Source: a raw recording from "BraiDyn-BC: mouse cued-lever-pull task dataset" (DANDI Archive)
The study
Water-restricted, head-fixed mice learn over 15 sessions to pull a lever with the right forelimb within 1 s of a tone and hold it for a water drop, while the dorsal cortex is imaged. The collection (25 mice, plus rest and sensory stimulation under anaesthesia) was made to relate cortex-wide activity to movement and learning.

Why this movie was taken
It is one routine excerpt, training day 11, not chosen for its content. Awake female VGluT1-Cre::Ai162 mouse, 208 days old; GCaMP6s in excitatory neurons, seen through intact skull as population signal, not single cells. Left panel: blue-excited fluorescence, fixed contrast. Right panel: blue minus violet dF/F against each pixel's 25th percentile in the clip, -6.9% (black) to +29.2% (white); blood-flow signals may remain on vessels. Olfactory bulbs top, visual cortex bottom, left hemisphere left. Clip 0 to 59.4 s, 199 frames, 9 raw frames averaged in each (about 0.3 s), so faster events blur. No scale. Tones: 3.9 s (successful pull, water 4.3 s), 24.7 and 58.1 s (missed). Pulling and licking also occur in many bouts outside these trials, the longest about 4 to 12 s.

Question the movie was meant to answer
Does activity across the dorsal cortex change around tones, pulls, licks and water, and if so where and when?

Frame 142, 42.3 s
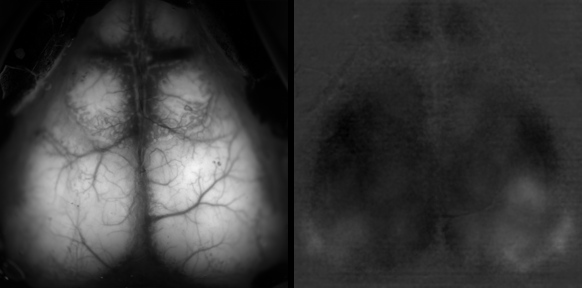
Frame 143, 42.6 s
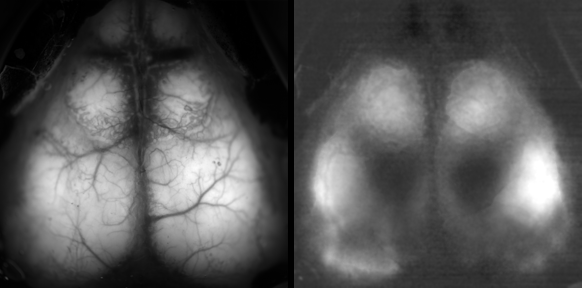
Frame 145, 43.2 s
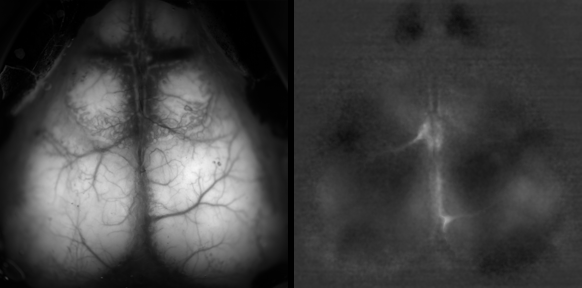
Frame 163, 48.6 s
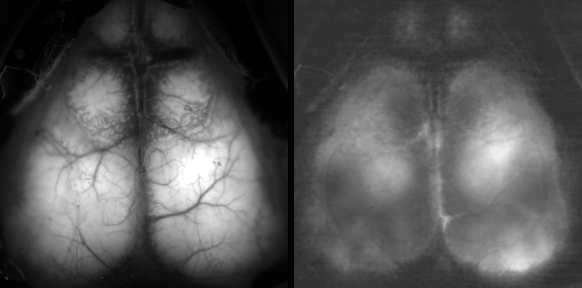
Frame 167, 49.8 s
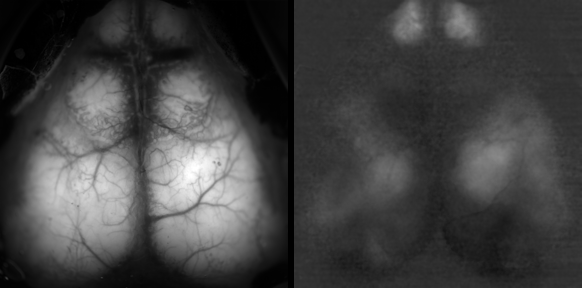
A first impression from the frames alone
Visual cortex switches on in both hemispheres, then the right alone holds at the ceiling for about 1.5 s during stillness, with internal patches. Seen: both visual areas light abruptly at 45.6 s, dip at 46.2 s, and then only the right saturates from 46.8 to 48.3 s. At 47.4 s a darker band separates a medial patch from a brighter posterolateral one, so it is not a uniform light change. Body movement is low by the recorded index. Knowledge: each visual cortex is mainly driven by the opposite eye, and different patches represent different parts of visual space. Inference: left-eye opening, gaze shift, moving object or light entering one field, or a spontaneous visual-cortex state. Duration argues for sustained or repeated drive.

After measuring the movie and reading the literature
Visual cortex flares mainly on right side
In a mouse working in a dark box, both visual cortices lit up together once and the right side then stayed brightly active for about two seconds, starting in the same video frame as a tiny jump of the brain image, which suggests an unrecorded movement rather than stillness.

What could not be tested comes first: the left eye was not filmed by the authors, no light record or retinotopic map is available here, and the full sequence was seen once, in one of six clips. The cause is therefore inference.

The event itself is real. Within 0.3 s, at 45.6 s, both visual cortices rose to about 13%, dipped at 46.2 s, and then right posterolateral cortex reached about 28% and stayed high to 48.3 s. The left fell to 8-11% without switching off, so 'the right alone' is too strong. The right-left difference of 19.9% compares with at most 7.3% either way in the rest of the clip. The right panel clips, but the unsaturated left panel shows the same plateau. A modest darker band separates two patches.

It behaves like neural activity. Image motion changes the region by under 1%. The violet signal, inferred from the two panels, falls and trails calcium by about 0.9 s, as blood flow would. Nine-frame averaging cannot make a one-sided signal, but it could merge repeated short bursts into a plateau.

'Stillness' is the weakest part of the first reading. Licking and pulling begin before the plateau ends. The brain image also makes its largest held displacement in the same frames, found again in an anterior crop that excludes visual cortex. Across six movies, 17 of 24 sudden visual rises begin with such a step, against 3.3 expected; 9 of 11 in this mouse. Two other mice do not follow (1 of 4, 0 of 2), and the continuous correlation here nearly vanishes without the event (r 0.11). I infer an unrecorded movement of eye, lid, face or body as the start of the event (about 70%), by changed visual input (40%) or by a non-visual route (30%). Spontaneous activity with weak coupling between hemispheres remains possible (22%).

Short one-sided visual events occur on either side in both other movies of this mouse. The long right-sided plateau repeats in 0 of 5 other movies, and 14 of 15 lever bouts here lack it.

Known work covers the ingredients: less bilateral activity in monocular V1 (PMC6510533), saccade input on a blank screen and head-rotation responses in the dark. The passages I read of the dataset paper do not report the event. What is left is one unusually strong case, worth matching to the deposited right-eye, face and body videos before more is claimed.

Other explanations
1. Non-visual gaze or head-effort input to V1 (about 30%, included above). For: V1 responds to saccades on a grey screen (PMC9534749) and to head rotation in the dark (PMC12541342); the image steps. Against: the head is fixed, and saccade responses outlast the saccade by only tens of milliseconds, so a 2 s plateau needs repeated or held signals.
2. Spontaneous activity with weak left-right coupling (about 22%). For: darkness; smaller one-sided events on either side in this mouse, also at rest; monocular V1 is less bilateral (PMC6510533). Against: size, duration and coincidence with the image step.
3. Epileptiform activity (about 4%). Against: reported events are large but brief and typically absent in visual cortex (PMC5604087); the authors saw no such signs. The 0.3 s averaging would hide brief repeated flashes, so it is not excluded.
4. Artefact (about 4%). A 0.3 px shift changes these regions by under 1%. Light reaching the camera should raise both channels, while implied violet falls. Blue alone shows the event. Bright midline vessels in frames 160-163 are residual blood-flow signal and separate.
5. Lever pull or licking: plateau begins 0.8 s before the recorded bout; 14 of 15 bouts lack it.

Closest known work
Nearest: PMC6510533 (opened, passages): mouse wide-field imaging; ongoing activity largely bilateral, less so in monocular V1, with one-sided responses to one-sided stimuli. Same: bilateral activity with a one-sided visual part. Differs: a visual task with known stimuli; left as new here is only one strong, 2 s, untriggered example in a dark non-visual task. PMC9534749 (opened, passages): saccade input to V1 without patterned vision; electrodes, one hemisphere. PMC12541342 (opened, passages): V1 and head rotation in the dark; passive rotation, electrodes. PMC10506534 (opened, passages): saccade-responsive cells; monitor in use. PMC5604087 (opened, passages): epileptiform flashes; brief, usually outside visual cortex. PMC12307678 (opened, passages): dataset paper; left-eye stimulus, right VISp.

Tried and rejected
Image motion as the cause of the brightness: rejected, under 1%. Display clipping as the source of the plateau: rejected, unsaturated blue shows it. Light on the camera: unlikely, implied violet falls. The visual flare itself fooling the image registration: rejected, anterior-only crop gives the same step. A continuous shift-activity rule: not supported in this clip without the event (r 0.11) and weak in two other mice (0.11, 0.19). Shift size predicting asymmetry: weak, r 0.06-0.23. Full sequence elsewhere: 0 of 5.
Limits: the image was already motion-corrected by the authors; 9-frame averaging limits timing to 0.3 s and could merge repeated short bursts into a plateau; levels depend on the 25th-percentile baseline of this clip; the implied violet is derived from two 8-bit panels and is biased upward where the right panel clips (up to 27% of the test region, frames 157-161); regions in other mice were placed by eye. The 3.3 expected count ignores dependence between bursts and the 0.05 px and 8% thresholds were each tried at one value.

